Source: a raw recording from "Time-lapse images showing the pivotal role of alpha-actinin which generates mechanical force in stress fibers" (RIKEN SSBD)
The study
The authors use shRNA against all four isoforms of the actin crosslinker alpha-actinin (a knockdown, not a knockout) in mouse C2C12 myoblasts and compare these cells with cells expressing a non-targeting shRNA. The dataset holds confocal time-lapses of stress fibers, FRAP of GFP-actin, and migration movies of sparse cells on fibronectin-coated glass or 2.3 kPa polyacrylamide gel.

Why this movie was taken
It is one of several control recordings in the single-cell migration assay, collected so that control and knockdown cells could be compared on stiff and soft surfaces. These are live non-targeting control cells, seeded sparsely on soft (2.3 kPa) fibronectin-coated gel and grown overnight. Grey is phase contrast; there is no fluorescence. Single panel, 37 C, 5% CO2; 25 frames, 10 min apart, 0 to 240 min; 0.441 µm per pixel, field 353 x 265 µm. No stimulus or drug is recorded. One of 7 focal planes (2 µm apart) is shown throughout; contrast is fixed, bright halos can clip, and drift is not corrected. Stationary blurred rings or shading are probably out-of-focus material or optics, and whole-field brightness changes probably instrumental (both inferred). The file was not chosen for its content and may be uneventful.

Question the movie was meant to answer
How do the position and shape of individual control cells on a soft gel behave over 4 h?

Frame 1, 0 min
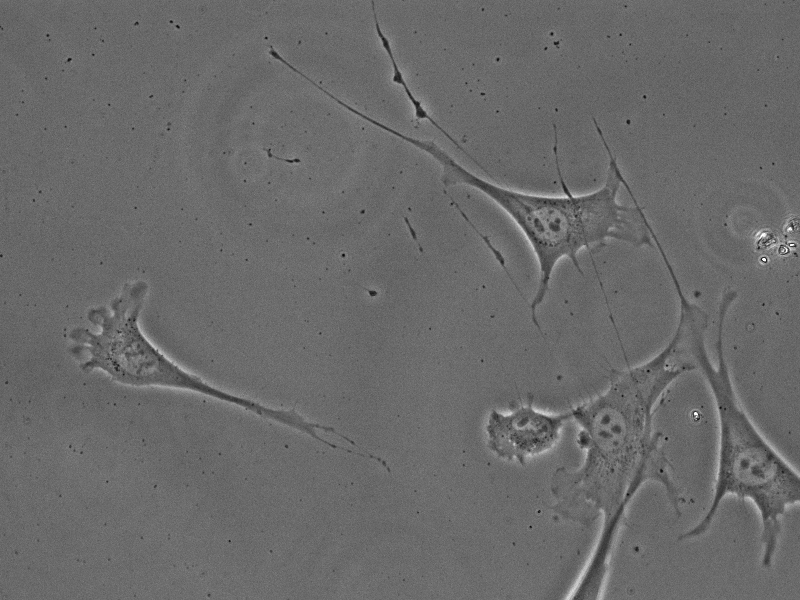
These mouse myoblasts, precursors of skeletal muscle, crawl by pushing out actin-driven protrusions, gripping fibronectin through integrin adhesions, and pulling the body and tail forward by myosin II contraction. Alpha-actinin crosslinks the actin filaments that carry this force; these controls retain it, so they set the baseline for the knockdown. A 2.3 kPa gel yields under traction, and in many adherent cell types such softness limits adhesion growth and spreading. The movie asks how far these cells move and how they reshape over 4 h.

After a night on the gel the cells are attached, and most are polarized. The isolated cell has a broad front split into blunt lobes, a nucleus close behind, and a long tail fraying into thin fibers, probably still anchored to the gel; this shape predicts movement toward the lobes, which one frame cannot show. The upper cell is stretched between several extensions, one very long and thin, suggesting competing adhesions. Thin, partly beaded strands also lie on the gel around it, at least one with no visible link to its body; these could be old processes or retraction fibres. The lower group is not truly single: a compact, granular cell touches a large, thinly spread cell whose lamella looks faint, partly because this frame is softly focused, while other cells' processes reach or cross it. Such contacts could restrain or redirect movement. No cell is rounded for mitosis.

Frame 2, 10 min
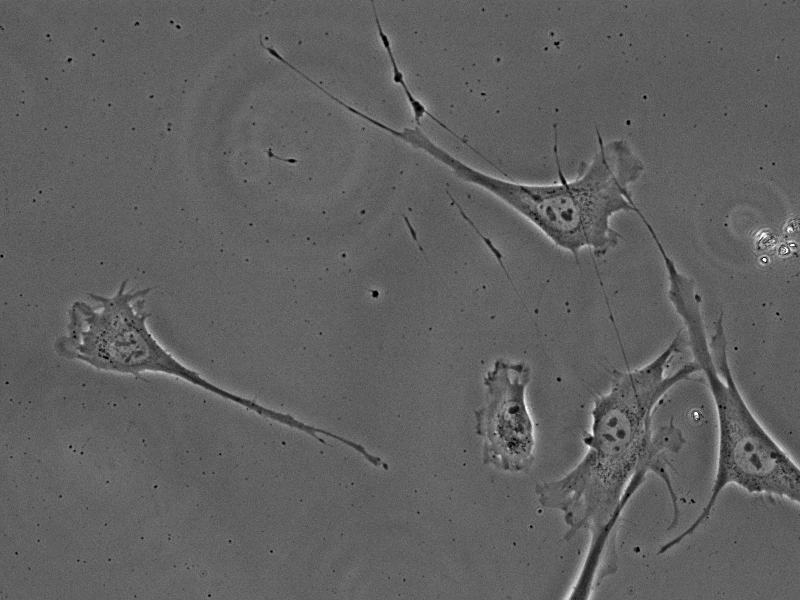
The cells remodel within ten minutes, some releasing old attachments while protruding elsewhere. The compact cell has lost its bridge to the large neighbour and lengthened across its former axis. A smooth, concave edge now faces the neighbour, with ruffled protrusions on the far side and at both ends. Repolarization after contact could explain this, with Rac-driven actin assembly kept away from a contractile edge, but simple rupture of a tensed bridge would also fit.

The upper cell has withdrawn its lower extension while spreading a new lamella at its far upper corner; its nucleus shifts slightly that way. This supports the competing-adhesions idea: one anchorage probably gave way to myosin II pull.

The isolated cell's body moves a few micrometres toward its front, as its shape predicted, and its lobes become ruffles and spikes. Its frayed tail has gathered into one strand, but the tip holds, so the rear has not released. In the lower-right cell, one process withdraws while another lengthens.

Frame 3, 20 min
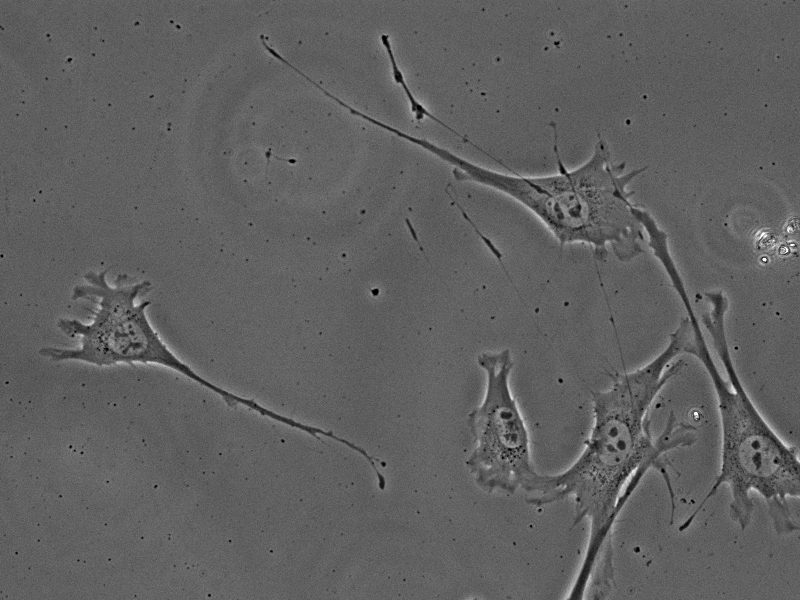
The cells keep testing several directions, and protrusions advance or collapse faster than bodies move. The compact cell flattens, draws its far end into a neck with a flared tip, and spreads its opposite end until it touches or overlaps the large neighbour's lamella again. Lasting repulsion after contact now looks less likely, although the edge between them stays smooth and concave, as expected of a margin under tension.

The upper cell's new corner lamella has collapsed to spikes while its lower margin spreads. Its long arm thins, and the nucleus advances about 4-5 µm away from that arm, so the body moves on although the arm's tip holds.

The right-hand cell withdraws its short lower process but spreads a lamella nearby, and a thickening advances roughly 30 µm along its long process to the upper cell, probably by actin-driven protrusion along an existing strand. Its nucleus hardly moves.

The isolated cell extends separate lobes, yet its nucleus barely shifts and its tail remains attached.

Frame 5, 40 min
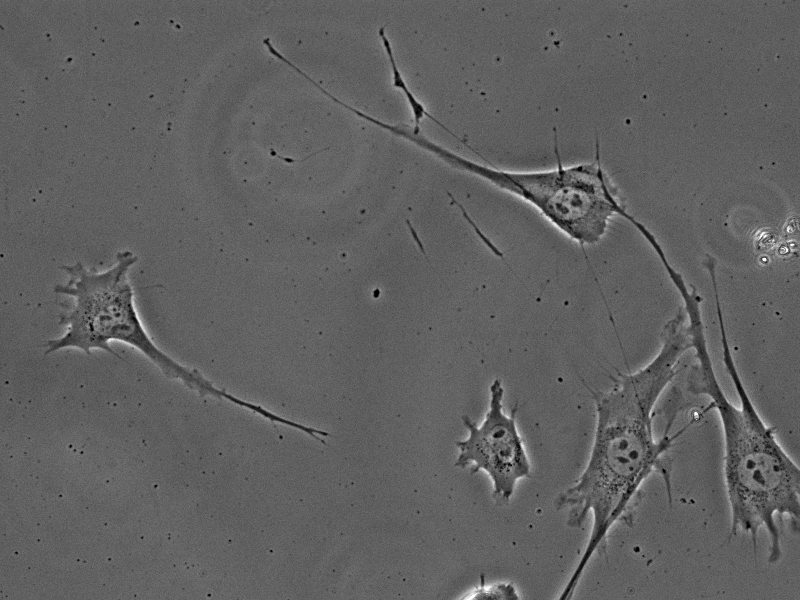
The isolated cell finally lets go at the rear: its tail tip, which had held until now, slides about 16 µm toward the body in each ten minutes. The nucleus advances roughly 12 µm in the first ten minutes, then almost stops while the proximal tail thickens. Adhesion failure under myosin II tension would let stored pull become forward movement, with cytoplasm probably returning from the tail; that the same tail slip later moved the body so little suggests the stored pull was soon spent. The front's lamella then breaks into spikes.

The compact cell keeps a narrow contact with its large neighbour at 30 min, then separates and shrinks into a spiky form by 40 min. This second separation fits either contact repulsion or tension; the neighbour now ruffles into the vacated space, so its protrusion is not suppressed there.

The upper cell pushes a lobe downward and withdraws it, with little net nuclear movement. The right-hand cell's lower fan likewise collapses to spikes, although its shorter upper process lengthens and thins. A thick, bright-edged cell enters below; too little is visible to judge its state.

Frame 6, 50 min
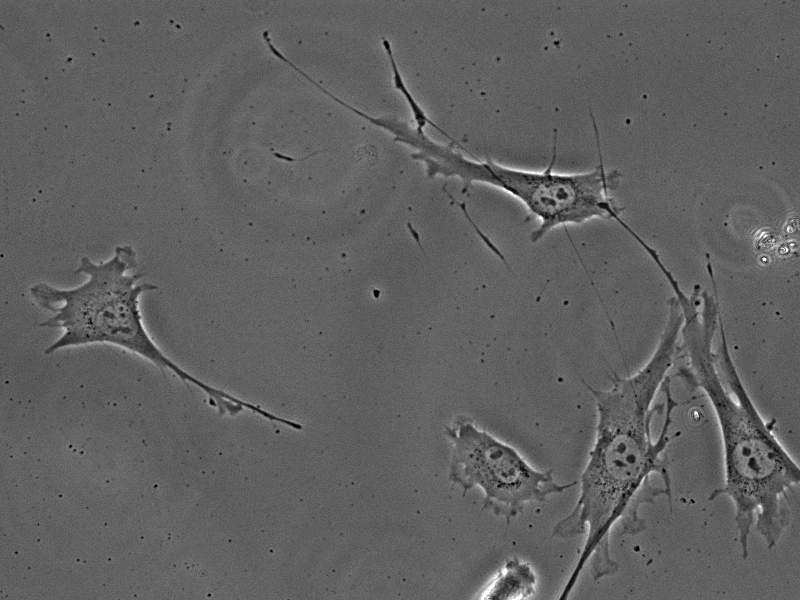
The upper cell reverses: its nucleus moves about 8 µm back toward the long arm, which widens and grows ruffled lamella while its tip stays put. An anchored extension that was trailing can therefore probably become the leading side when actin assembly shifts there.

The compact cell respreads rapidly from its spiky form into a scalloped lamella, and its nucleus shifts roughly 9 µm toward that side. Its opposite edge stays smooth, yet one process reaches almost to the large neighbour, which argues against lasting repulsion.

A dark process from a cell below, which crosses the large neighbour, loses its bridge to the right-hand cell: the branch shrinks to a short, bulb-tipped stub, as expected if a tensed link failed. The neighbour's nucleus hardly moves. The right-hand cell's nucleus moves about 6 µm toward its upper processes as lamella spreads around their bases.

The isolated cell's tail shortens another 12 µm or so and its front rebuilds lobes, but its nucleus barely advances. Tail release alone thus does not guarantee body movement.

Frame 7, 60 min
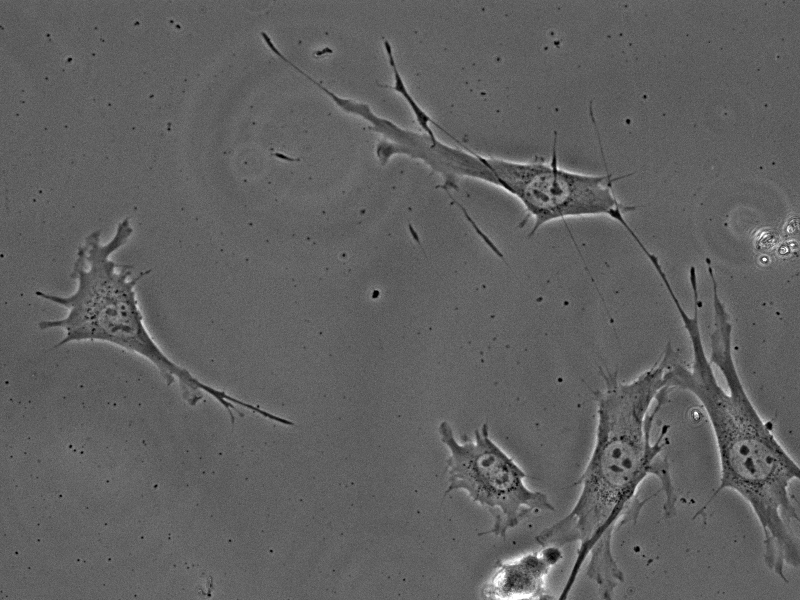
The upper cell carries its reversal through. Lamella advances some 20 µm along the long arm, whose tip still holds, and the nucleus follows by about 4 µm while the opposite end draws in to a blunt margin. This strengthens the view that an anchored extension can become the front.

The large neighbour's long upper arm shortens by roughly 20 µm into a broad, spiky margin, yet its lower lamella extends toward the entering cell and its nucleus barely moves. Its upper margin still touches or overlaps the right-hand cell's broad side arm, so the two may still share load. The right-hand cell also converts its upper lamella into narrower processes, with new spreading along one.

The compact cell withdraws the process facing its neighbour and shifts its nucleus 4-5 µm away, again fitting repulsion or tension release.

The isolated cell narrows its lobes into projections and barely moves. The entering cell bears rounded, bleb-like lobes, so contractile blebbing or early death is possible; neither is established.

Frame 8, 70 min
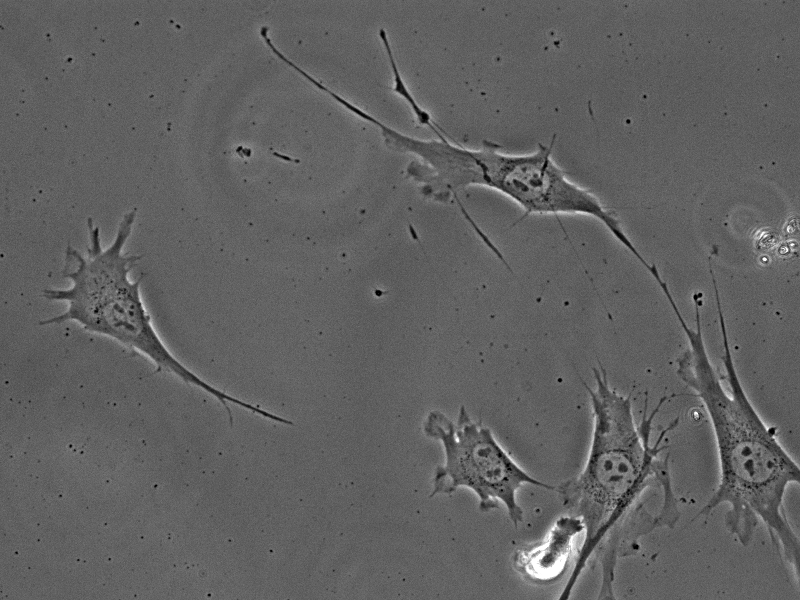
The upper cell turns its reversal into real displacement: its nucleus moves about 9 µm toward the long arm, although the lamella along that arm has collapsed to a thin strand and spreading now occurs closer to the body. Its other end is drawn into a taper along the strand to the right-hand cell. Stable anchorage plus myosin II contraction could therefore advance the body without continuous lamellar growth ahead.

The right-hand cell and its large neighbour lose their broad contact. Thin, beaded strands remain, joining the right-hand cell to the branched end of the dark process that crosses the neighbour. The neighbour's nucleus shifts roughly 4-5 µm away while the other's barely moves, suggesting released tension.

The compact cell touches or overlaps the neighbour again by a narrow tip, even as its nucleus moves about 4 µm away, weakening lasting repulsion once more.

The isolated cell remodels its front projections without advancing. The entering cell shifts inward, now ragged and strongly bright-edged; poor attachment or death is possible, but unproven.

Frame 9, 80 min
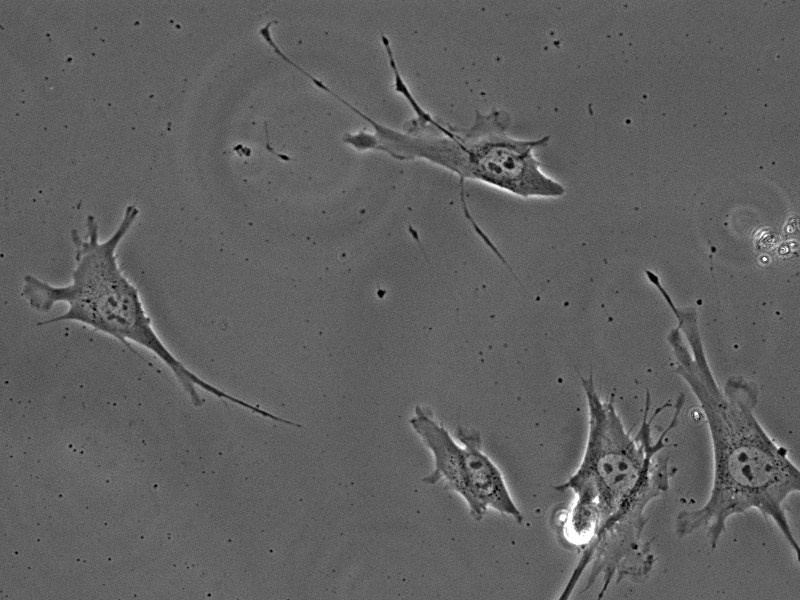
The upper cell finally breaks free of the right-hand cell. Its rear draws in by about 50 µm to a short, blunt end, and its nucleus advances about 14 µm, the largest step so far, as a blunt lobe spreads beside the still-anchored long arm. The right-hand cell keeps a bulb-tipped piece of the link, so rupture or separation under myosin II tension probably removed a rear restraint. As with the isolated cell's first tail slip, body movement accompanies the release, perhaps helped here by a front already anchored and pulling.

The right-hand cell also withdraws its other thin upper process by roughly 55 µm, leaving a ruffle near the body, and spreads along the retained process. Its nucleus hardly moves, and its beaded contact with the branched process is gone.

The compact cell loses contact again, narrowing into a spindle as its nucleus moves 7 µm away. The isolated cell extends one front lobe but advances only about 4 µm.

The bright-edged cell compacts and shifts about 17 µm onto the neighbour's margin; dragging, crawling or early engulfment are all possible.

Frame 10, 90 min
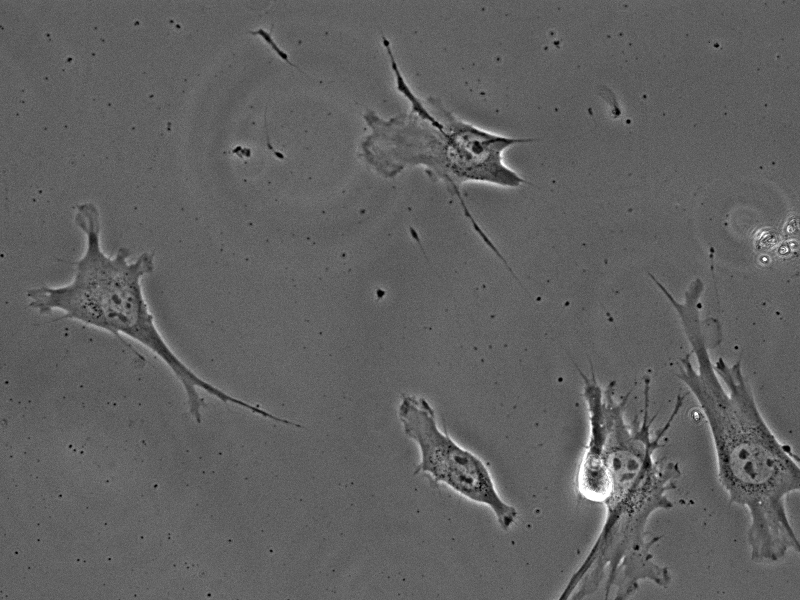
The upper cell now moves by spreading a broad front rather than hauling on its long arm. The arm has parted, leaving its tip stuck to the gel, yet the nucleus advances about 16 µm the same way while a wide lamella opens at the arm's base and the rear draws in to a concave edge between two points. This weakens the idea that the arm's anchorage pulls the body forward: nearer adhesions beneath the lamella probably carry traction, with myosin II retracting the rear.

The bright-edged cell shifts about 20 µm up the neighbour's margin behind what looks like a thick, flared process. If that process is its own, it is crawling along or over the neighbour, making death or engulfment less likely.

The compact cell keeps its spindle shape and moves another 7 µm away, its most sustained run. The right-hand cell extends one upper process and trades its lower-left fan for a downward lamella. The isolated cell swaps front lobes without advancing.

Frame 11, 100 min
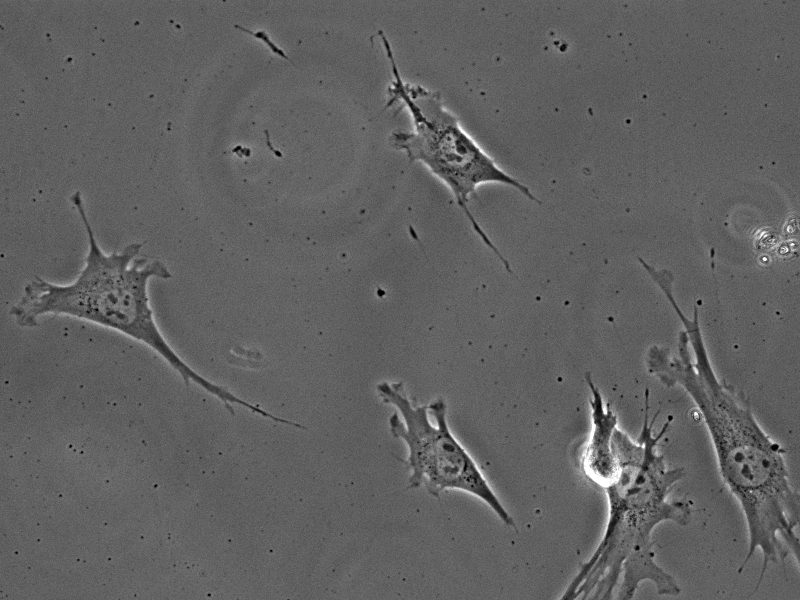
The crawling cells diverge over this interval: protrusion helps only where it persists or the rear gives way. The upper cell loses most of the broad lamella opened by 90 min, and its nucleus continues only about 5 µm. Its leading ruffles now gather on a beaded strand that has lain beside it since the start, so it may be shifting its front there. Its two rear points become one taper, and a lower corner is drawn out along a second old strand on the gel.

The compact cell makes another step of about 8 µm, splitting its front into lobes while its flared rear foot thins into a tail whose tip holds. Anchorage there is probably storing tension.

The bright-edged cell moves about 8 µm into its process, which shortens, thickens and is continuous with the body. That makes active crawling the best reading. The neighbour beneath withdraws its upper lamella and shifts its nucleus about 8 µm away, perhaps yielding.

The right-hand cell swaps its lower lamella for spikes and an upper side fan. The isolated cell ruffles and extends its front about 10 µm, but its nucleus stays and its tail holds.

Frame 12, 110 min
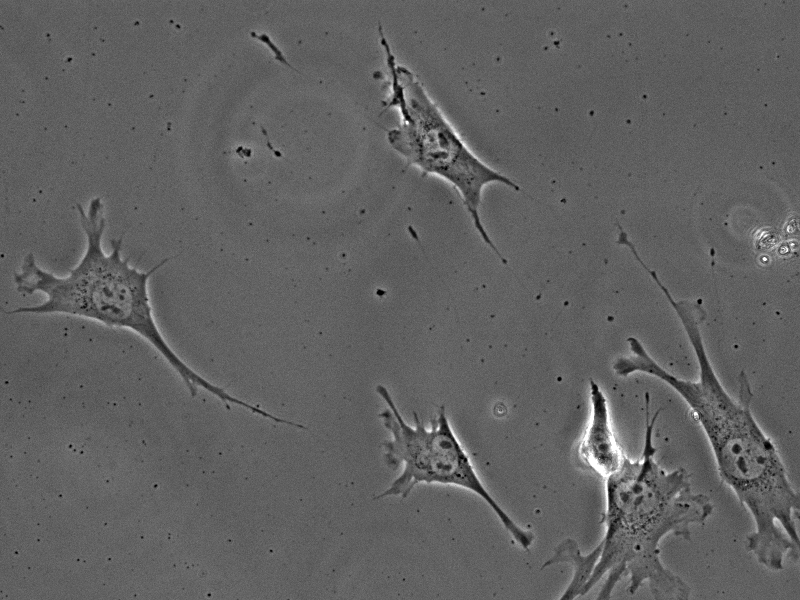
The bright-edged cell and its large neighbour now draw apart, strengthening the case for active crawling. The former's body moves about 8 µm along its process, flattens enough for its granules to show and overlaps the neighbour less. The neighbour's nucleus shifts about 5 µm the other way as it spreads at its side and lower corner. Release of a shared load or steering after contact would both fit.

The compact cell's run stalls: its front lobes shrink to spikes and its nucleus moves only 2-3 µm. Its tail pushes about 11 µm outward into a flared foot, so my 100 min picture of an anchored tail storing tension was wrong, or that tension was not released; actin assembly has probably resumed there.

The upper cell keeps going, its nucleus advancing about 7 µm while its ruffled front stays gathered along the beaded strand and its lower corner lengthens along the second strand. With no broad lamella, rear contraction or traction under the body is again favoured. The right-hand cell extends its upper process nearly 20 µm and reshapes its side fan into a fork, with little nuclear movement. The isolated cell exchanges front lobes while its tail holds.

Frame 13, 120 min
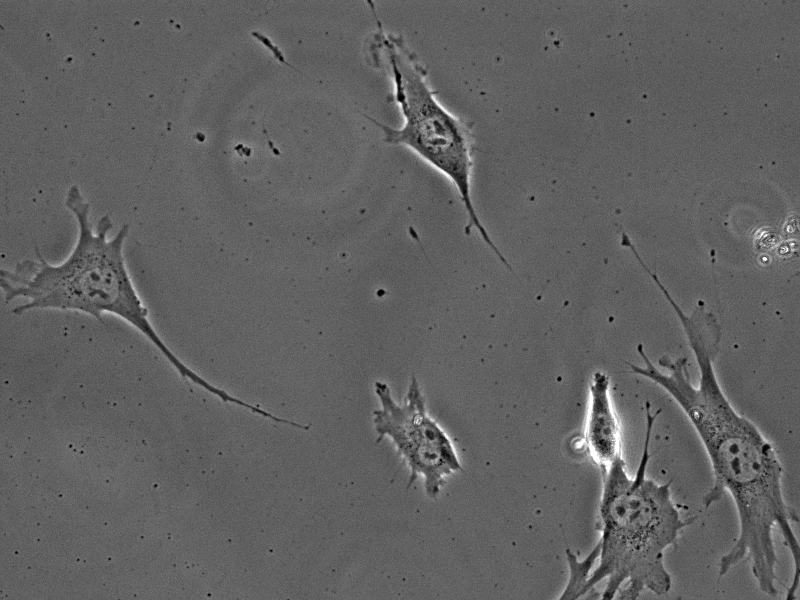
The compact cell lets go at the rear. Its tail, still growing outward at 110 min, recoils about 45 µm and leaves a spiky margin, while its nucleus moves about 7 µm toward the holding front. My 110 min alternative, that the tail's tension was merely unreleased, now looks better: the foot was probably gripping until its adhesions failed under myosin II pull. Most of the recoil returned tail to the body instead of driving it forward.

The isolated cell advances without rear release. Its front lobes widen and partly merge into lamella, its nucleus moves roughly 8 µm, and its anchored tail lengthens, so persistent front traction can suffice.

The upper cell turns. It withdraws one rear prong and its nucleus moves about 7 µm, no longer along its former arm but close to the line of the beaded strand, around which new lamella gathers. The strand may offer a more adhesive path; in epithelial cells, deposits left on the substrate steer later movement (PMC8257581).

The bright-edged cell moves 7-10 µm farther from its neighbour behind a ruffled, blunt tip and flattens, again favouring active crawling; the sphere at its side could be a bleb or debris. The neighbour's nucleus retreats about 7 µm, but it extends a point toward the departing rear, which argues against simple repulsion. The right-hand cell swaps its forked fan for spikes and lengthens lower processes, its nucleus nearly still.

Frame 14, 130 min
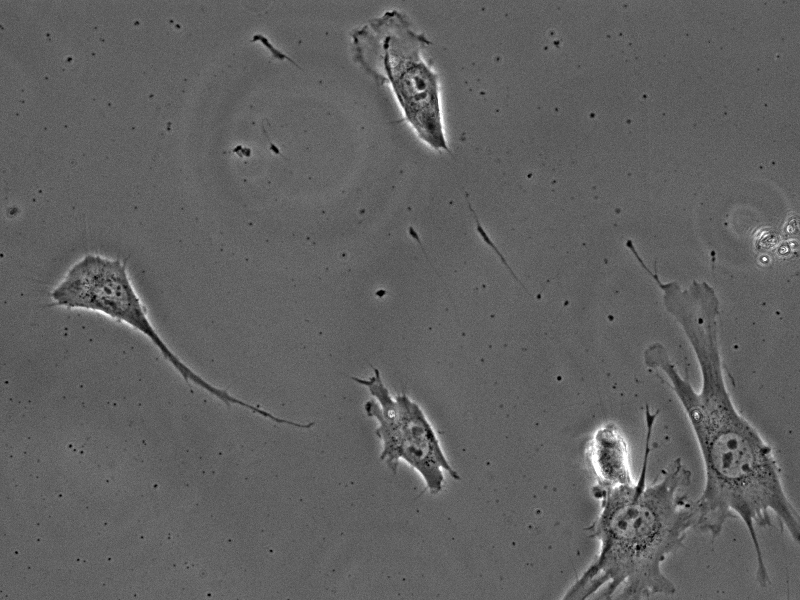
The upper cell makes its largest step yet by running along the beaded strand. Its nucleus moves about 22 µm almost parallel to it as lamella opens ahead around it, while its rear retracts to a blunt end and lets go of the older lower strand, which lies where it did before the cell reached it. The strand ahead could guide the cell by favouring adhesion, and losing the rear hold would remove a restraint; this interval does not separate the two.

The isolated cell fails in the opposite way. Its front lobes collapse by roughly 25-30 µm and its nucleus slips about 6 µm toward the still-anchored tail, largely undoing the last advance. My 120 min suggestion that front traction can suffice holds only while the front stays gripped.

The bright-edged cell loses its blunt tip and contracts about 20 µm back toward its neighbour, leaving faint fibers ahead. Its crawling has stopped or reversed; detachment, blebbing or death becomes plausible again.

That neighbour's nucleus retreats about 6 µm further, and its side lamella meets or overlaps the right-hand cell, which spreads its upper processes into lamellae. The compact cell resumes, advancing about 7 µm.

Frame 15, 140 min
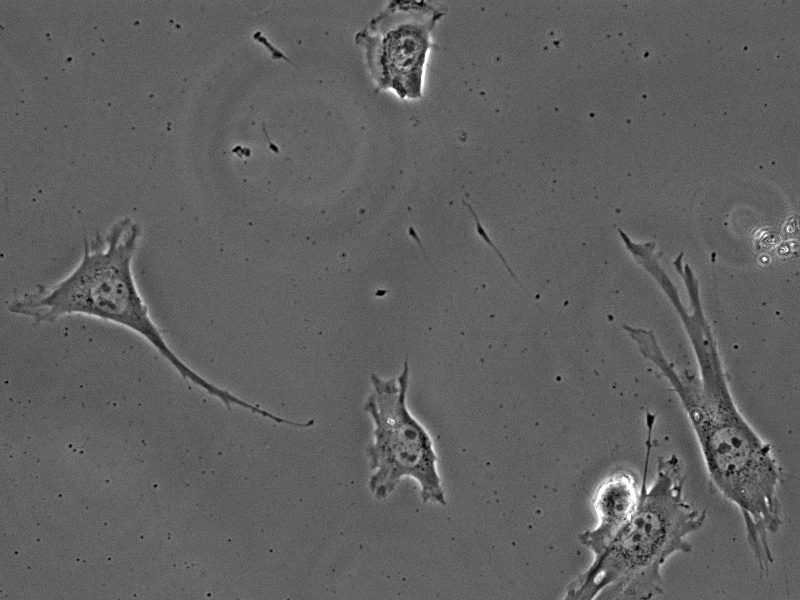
The right-hand cell now polarizes after two hours of testing directions. Its upper lamella splits into two processes, one thickening about 30 µm along the thin strand ahead. The shorter process spreads about 18 µm farther, while the far side and lower margin draw in. Its nucleus still moves only about 3-4 µm. Its contact with the large neighbour is gone; withdrawal on both sides suits either steering after contact or a weak link failing.

The bright-edged cell rounds up and recoils about 19 µm onto that neighbour, whose nucleus shifts 5-6 µm away. Lost adhesion with cortical contraction is likely: in HeLa cells, partial detachment is enough to trigger actomyosin-driven rounding outside mitosis (PMC10165398). Mitotic rounding joins detachment and death as a possibility, but no chromosomes are resolved.

The upper cell moves another 14-16 µm in nearly the same direction as its rear draws in to a blunt edge, so its fast run outlasts the release of its rear. The isolated cell rebuilds two front projections by nearly 20 µm, but its nucleus and tail tip stay put: new protrusions have not yet produced useful traction. The compact cell sprouts a narrow process and moves only about 3 µm.

